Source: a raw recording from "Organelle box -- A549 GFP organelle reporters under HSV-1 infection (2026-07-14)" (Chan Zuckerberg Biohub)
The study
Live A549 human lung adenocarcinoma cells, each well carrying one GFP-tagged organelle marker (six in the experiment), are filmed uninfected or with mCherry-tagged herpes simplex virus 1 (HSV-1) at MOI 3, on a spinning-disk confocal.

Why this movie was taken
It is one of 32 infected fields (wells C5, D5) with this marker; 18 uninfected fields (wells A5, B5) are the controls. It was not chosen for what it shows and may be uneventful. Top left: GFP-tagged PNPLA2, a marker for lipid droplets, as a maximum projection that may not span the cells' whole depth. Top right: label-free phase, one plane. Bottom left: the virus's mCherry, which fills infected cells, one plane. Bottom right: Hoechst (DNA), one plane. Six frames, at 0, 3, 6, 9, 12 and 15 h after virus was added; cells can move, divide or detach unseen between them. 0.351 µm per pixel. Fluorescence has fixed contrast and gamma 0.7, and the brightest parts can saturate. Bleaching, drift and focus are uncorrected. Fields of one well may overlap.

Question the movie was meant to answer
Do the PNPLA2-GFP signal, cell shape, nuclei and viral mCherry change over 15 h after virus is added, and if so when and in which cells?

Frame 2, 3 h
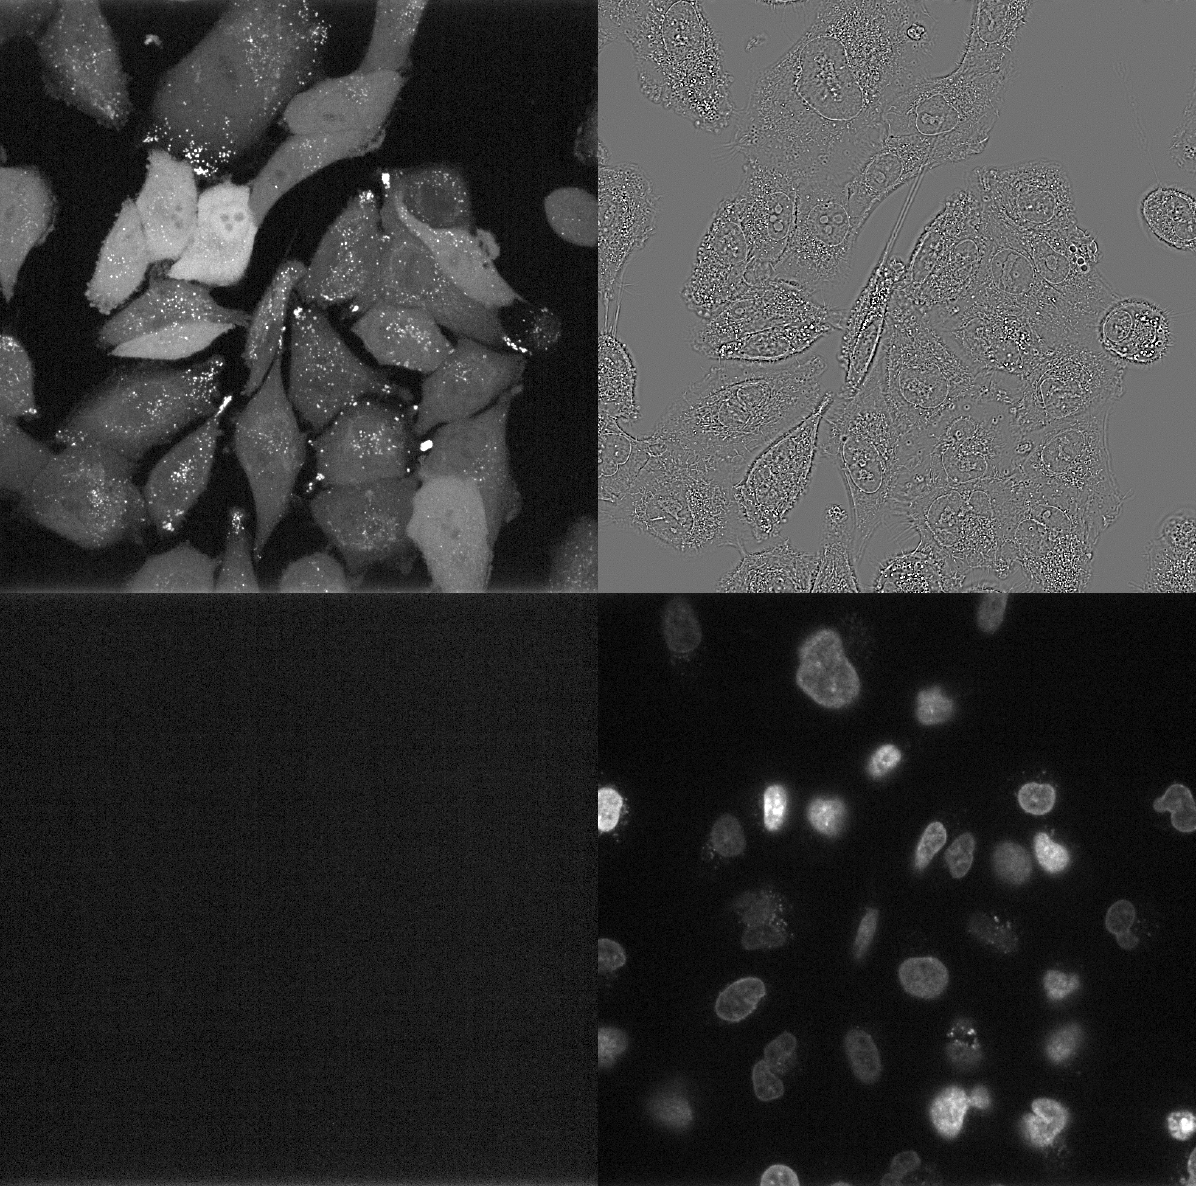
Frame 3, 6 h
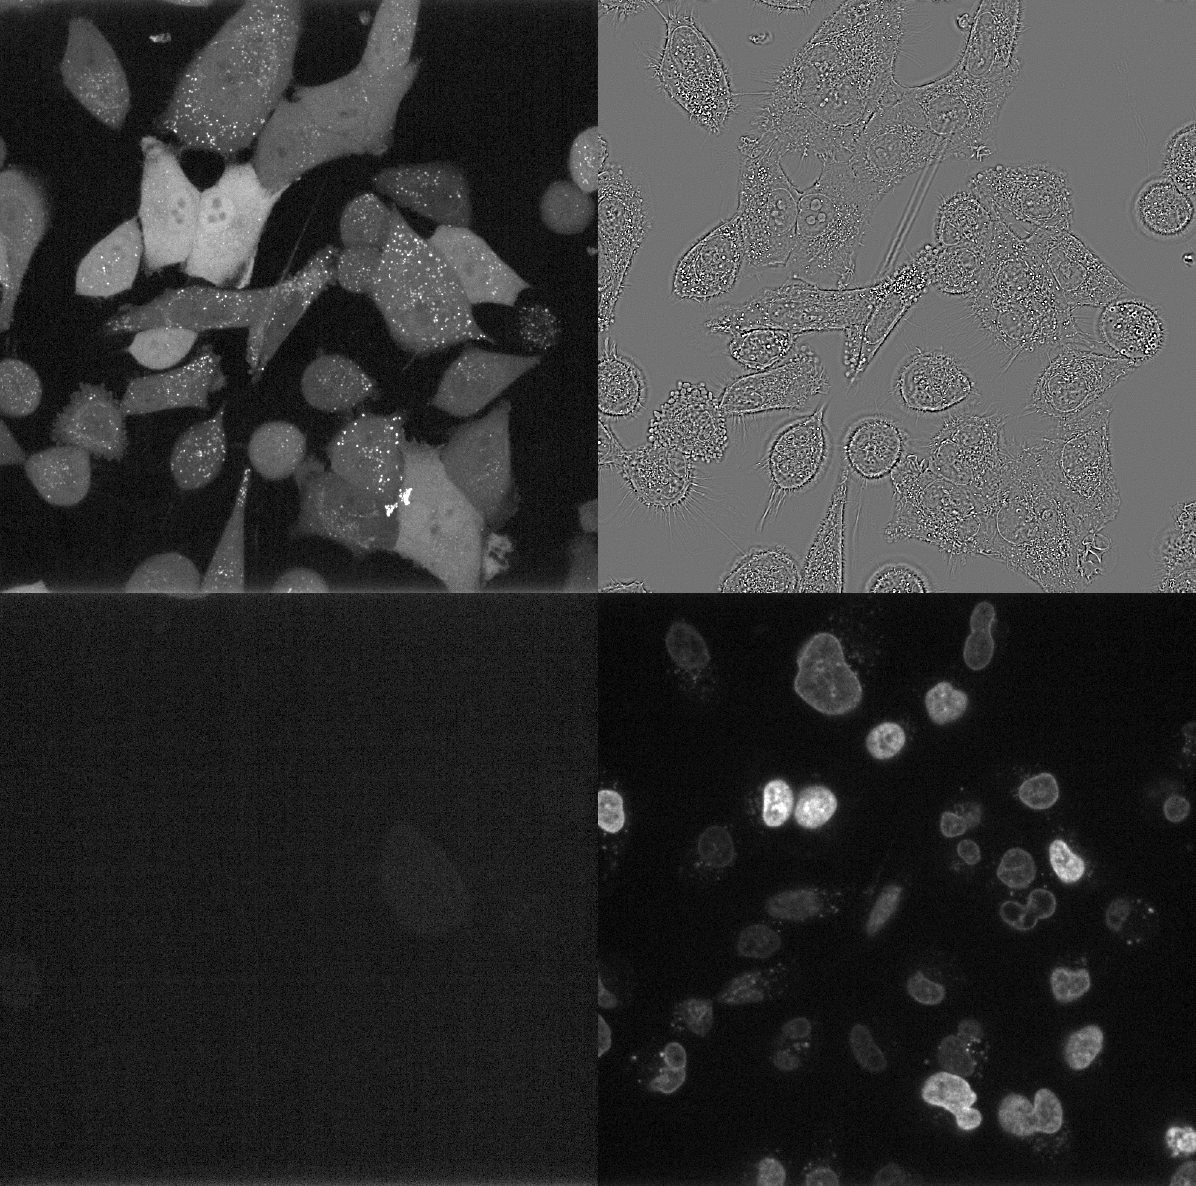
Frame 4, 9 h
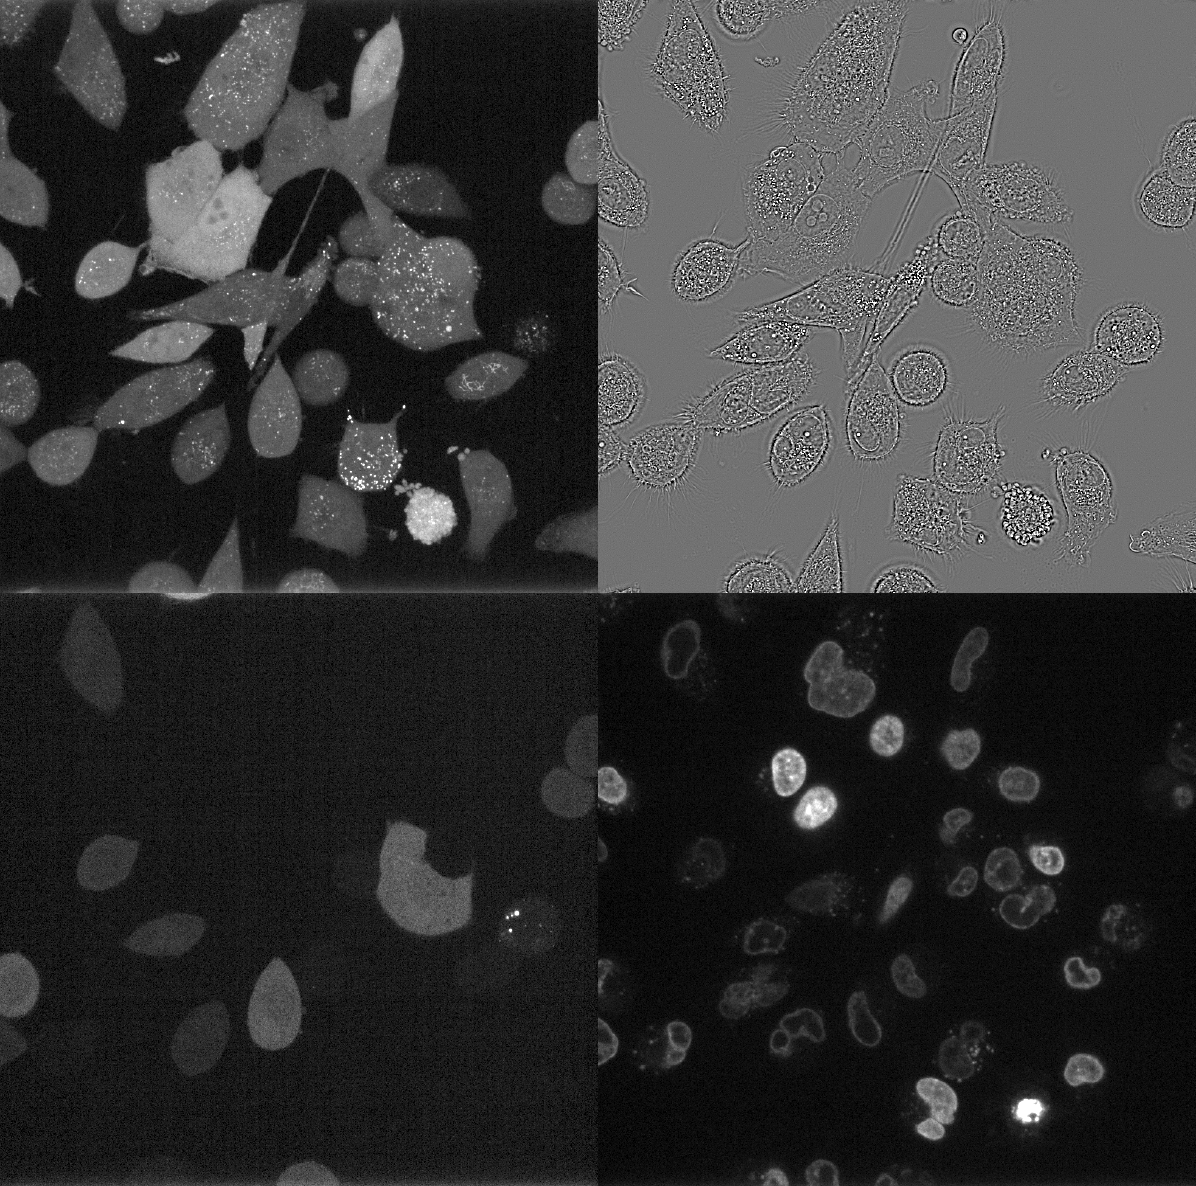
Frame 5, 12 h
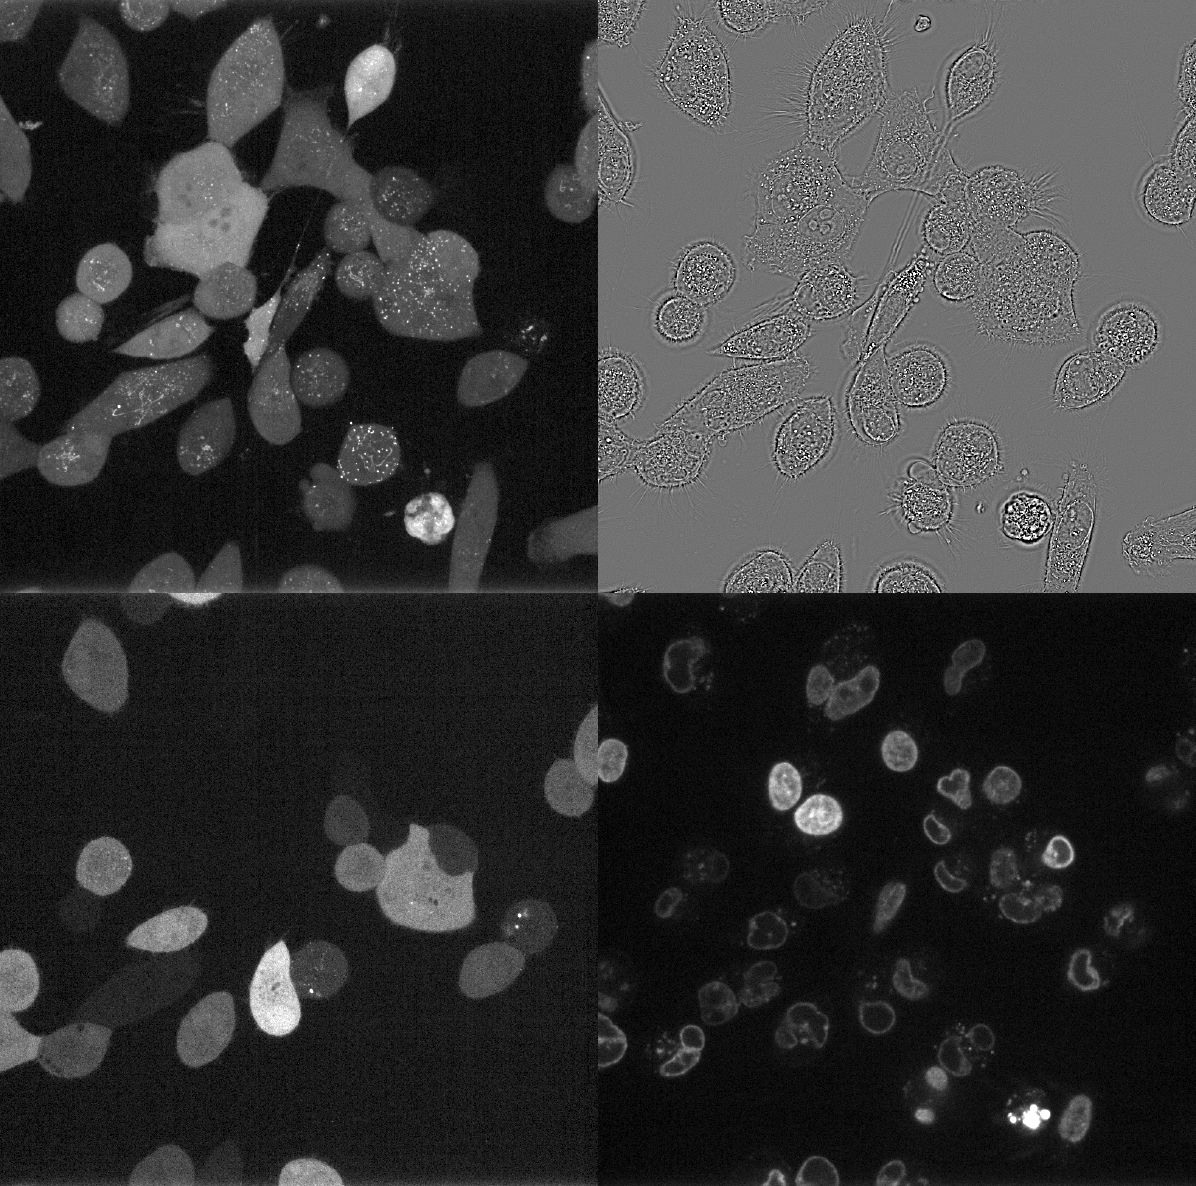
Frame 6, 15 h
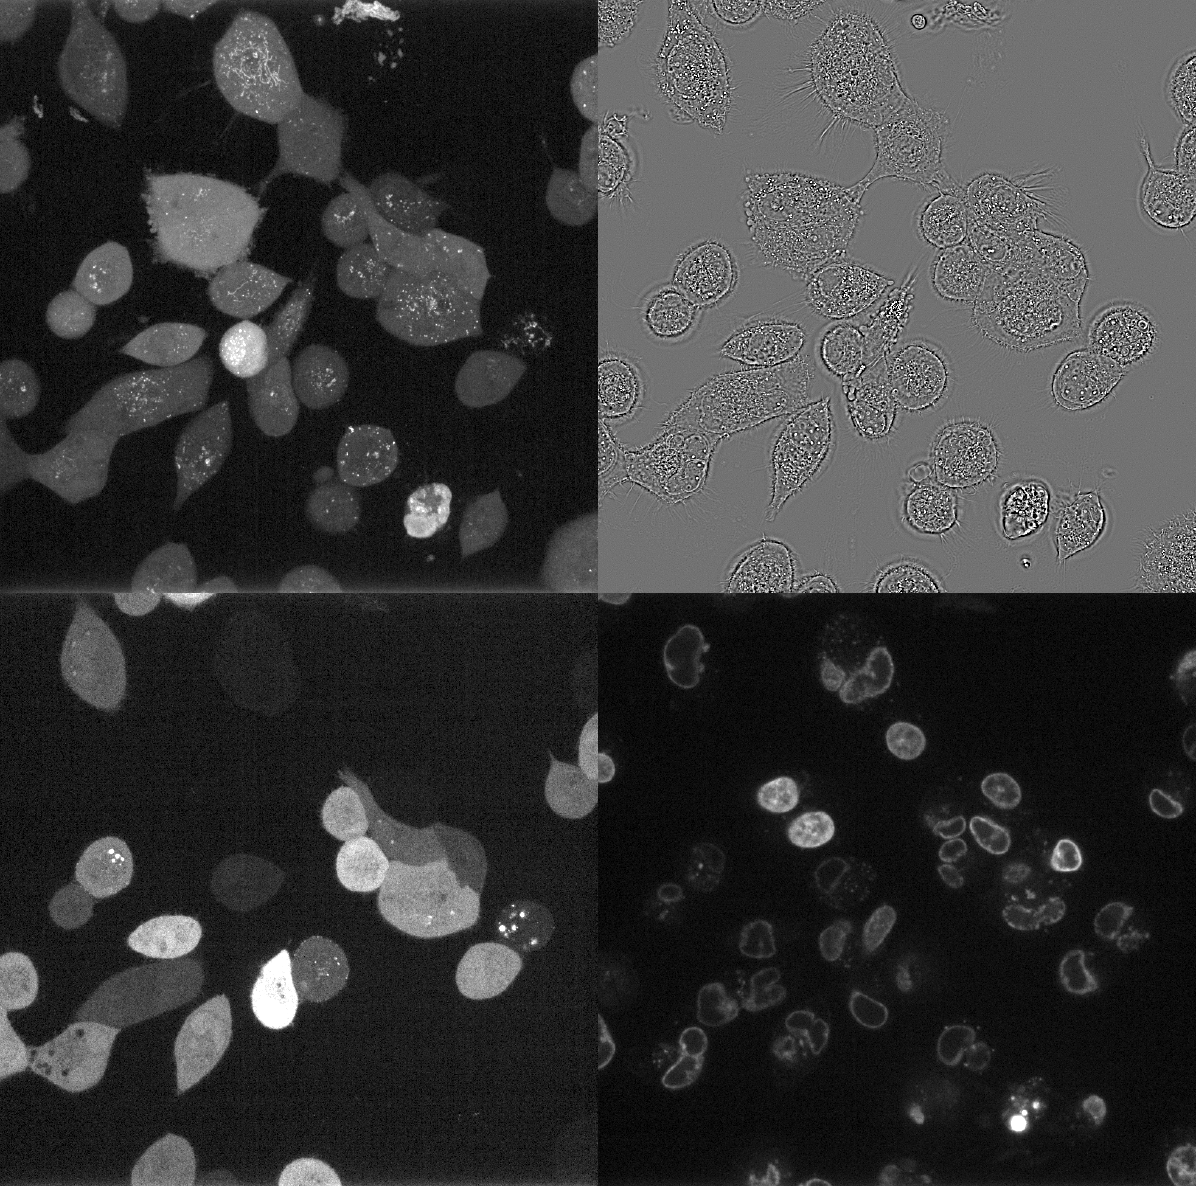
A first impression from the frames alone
PNPLA2 changes from separate puncta to curved strands or a network in single infected cells, transiently. Seen: strands appear in different cells at different times, with weak mCherry in three of them and later after onset in the round one, and the lower-right cell loses them as mCherry rises. The notes report similar strands in two other infected fields, and mainly perinuclear arcs in uninfected ones. Inference: droplets may line up on bundled microtubules, or the lipase may move onto ER-like membrane when droplets shrink or their surface is disturbed. The transience suggests a passing stage of infection rather than a fixed cell type.

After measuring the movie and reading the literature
Fat-droplet enzyme sometimes forms threads in infected cells
In 25 of 274 images of cells from herpes-infected wells at 9-15 hours, against 1 of 107 from uninfected wells, the fat-splitting enzyme PNPLA2 appeared as long threads instead of only dots, and in the few cells that could be followed the threads later broke up or clumped; the cause is unknown.

Tests the claim needs but lacks come first. No unselected cell-by-cell tracking aligned to mCherry onset was run. No shape-matched uninfected comparison was run. Z-stacks and tubulin, ER, Golgi or lipid markers are not available. Two automatic line detectors came out against the claim: they found no excess in infected fields, although they were confounded by crowded droplets, sheets and edges.

PNPLA2 (ATGL) starts triglyceride breakdown; here its GFP fusion marks puncta, taken to be lipid droplets, over a cytosolic haze. In all 4 named cells the puncta give way to curved strands. Three have a later frame, and all three lose or clump the strands. The upper cell forms its network in the last frame, so its fate is unknown.

Strands also occur in all 3 other infected fields opened. In shuffled crops scored with mCherry hidden, strict strands were in 25 of 274 crops from infected wells at 9-15 h (about 22 cells), 0 of 24 at 0-3 h, and 1 of 107 uninfected. By mCherry the late counts were 2/75 (none), 8/53 (just on), 9/73 (mid) and 6/73 (high). Just-on plus mid exceeds uninfected (p = 0.0003) and mCherry-negative neighbours (p = 0.012), but not high mCherry (p = 0.36). Crops recur over frames and come from two infected wells, so these p values are optimistic. A lenient score showed no such excess (p = 0.49).

Timing is looser than first written. Of ten eye-picked cells, strands coincided with first detectable mCherry in 7 (one or two marginal), followed it by a frame in 2 and preceded it in 1. Five of six with a later frame lost or clumped their strands by the next one; the sixth kept fragments. Three blind-scored cells were positive in two consecutive frames. So "temporary" is supported in tracked cells; "brief" and "only at weak mCherry" are not.

The GFP panel is a maximum projection reduced in size. Puncta at different depths could merge, especially in rounded cells. Smooth unsaturated lines of 10-14 µm, some in spread or spindle cells, make this unlikely but do not exclude it.

Cause is untested. I lean to redistribution along virus-reorganised microtubules, since the nearest paper opened, PMC2882321, shows transient linear ICP0 structures and microtubules ending as globules. PNPLA2 held on ER/Golgi membrane is a close rival, mitochondria less so, and contraction or stress remains open.

No paper accompanies the data. My limited open-access searches found no report of PNPLA2 strands in HSV-1 infection. That strand-like PNPLA2 pattern, in a minority of infected cells, is what remains as new.

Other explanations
1. PNPLA2 on ER, ERGIC or Golgi membrane (about 30%). For: ATGL accumulates on ER when COPI-dependent delivery is blocked; juxtanuclear position; perinuclear sheets in uninfected cells. Against: long parallel lines are atypical of Golgi. Untested.
2. Mitochondria, which elongate and branch in HSV-1 infection (about 12%). For: a check. Against: PNPLA2 is not a mitochondrial marker, and that branching was greatest late. Untested.
3. Rounding, contraction or stress rather than virus stage (about 13%). For: strands in one uninfected cell and in cells without detectable mCherry; infected-well cells contract and few rounded uninfected cells were available. Against: mCherry-negative cells in the same wells score 2/75, though these were not matched for shape. The matched comparison was not run.
4. Projection or display effect (about 5%): puncta at different depths may merge into lines, most easily in rounded thick cells. Against: smooth 10-14 µm lines, some in elongated or spread cells, absent from the same cell in neighbouring frames. Not excludable without the stacks.

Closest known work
Nearest: PMC2882321 (passages opened). HSV-1 ICP0 transiently forms linear cytoplasmic structures (16% of cells at 4 h after cycloheximide release, rare by 6 h) and microtubules end as globules. Same: a linear-then-globular order in infected cells. Differs: ICP0 and tubulin, Vero cells, no lipase or droplets.
PMC9262197 (passages opened): HSV-1 in U2OS transiently enlarges droplets, branches mitochondria, disperses Golgi and compacts microtubules. Differs: no PNPLA2, no strands, cells fixed or frozen.
PMC3138737 (passages opened): ATGL sits on ER when GBF1/COPI delivery fails. Differs: no virus.
PMC9366835 (passages opened): contact-site proteomics including HSV-1; no PNPLA2 strands in the passages read.
PMC7316345 and PMC11406995: openings of abstracts only; hepatitis C virus and ATGL, and Rab6 in HSV-1 egress.
Left as new: PNPLA2-GFP itself becoming strand-like in a minority of HSV-1-infected cells.

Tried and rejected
Hessian skeleton and oriented-line detectors: no infected/uninfected contrast, because droplet chains, sheets and edges fired; the second did mark visible strands, the first missed some. Lenient blind score: no excess of just-on plus mid cells over uninfected. Strands only at weak mCherry: rejected (6/73 at high). Always gone by the next frame: rejected (three cells strict twice). Bleed-through and saturation: unlikely, but phase, mCherry and Hoechst are single planes, so lack of matching texture is weak evidence. Limits: one scorer who had already seen many frames; infected and uninfected shapes are recognisable; crops include neighbouring cells, so mCherry may be misassigned.

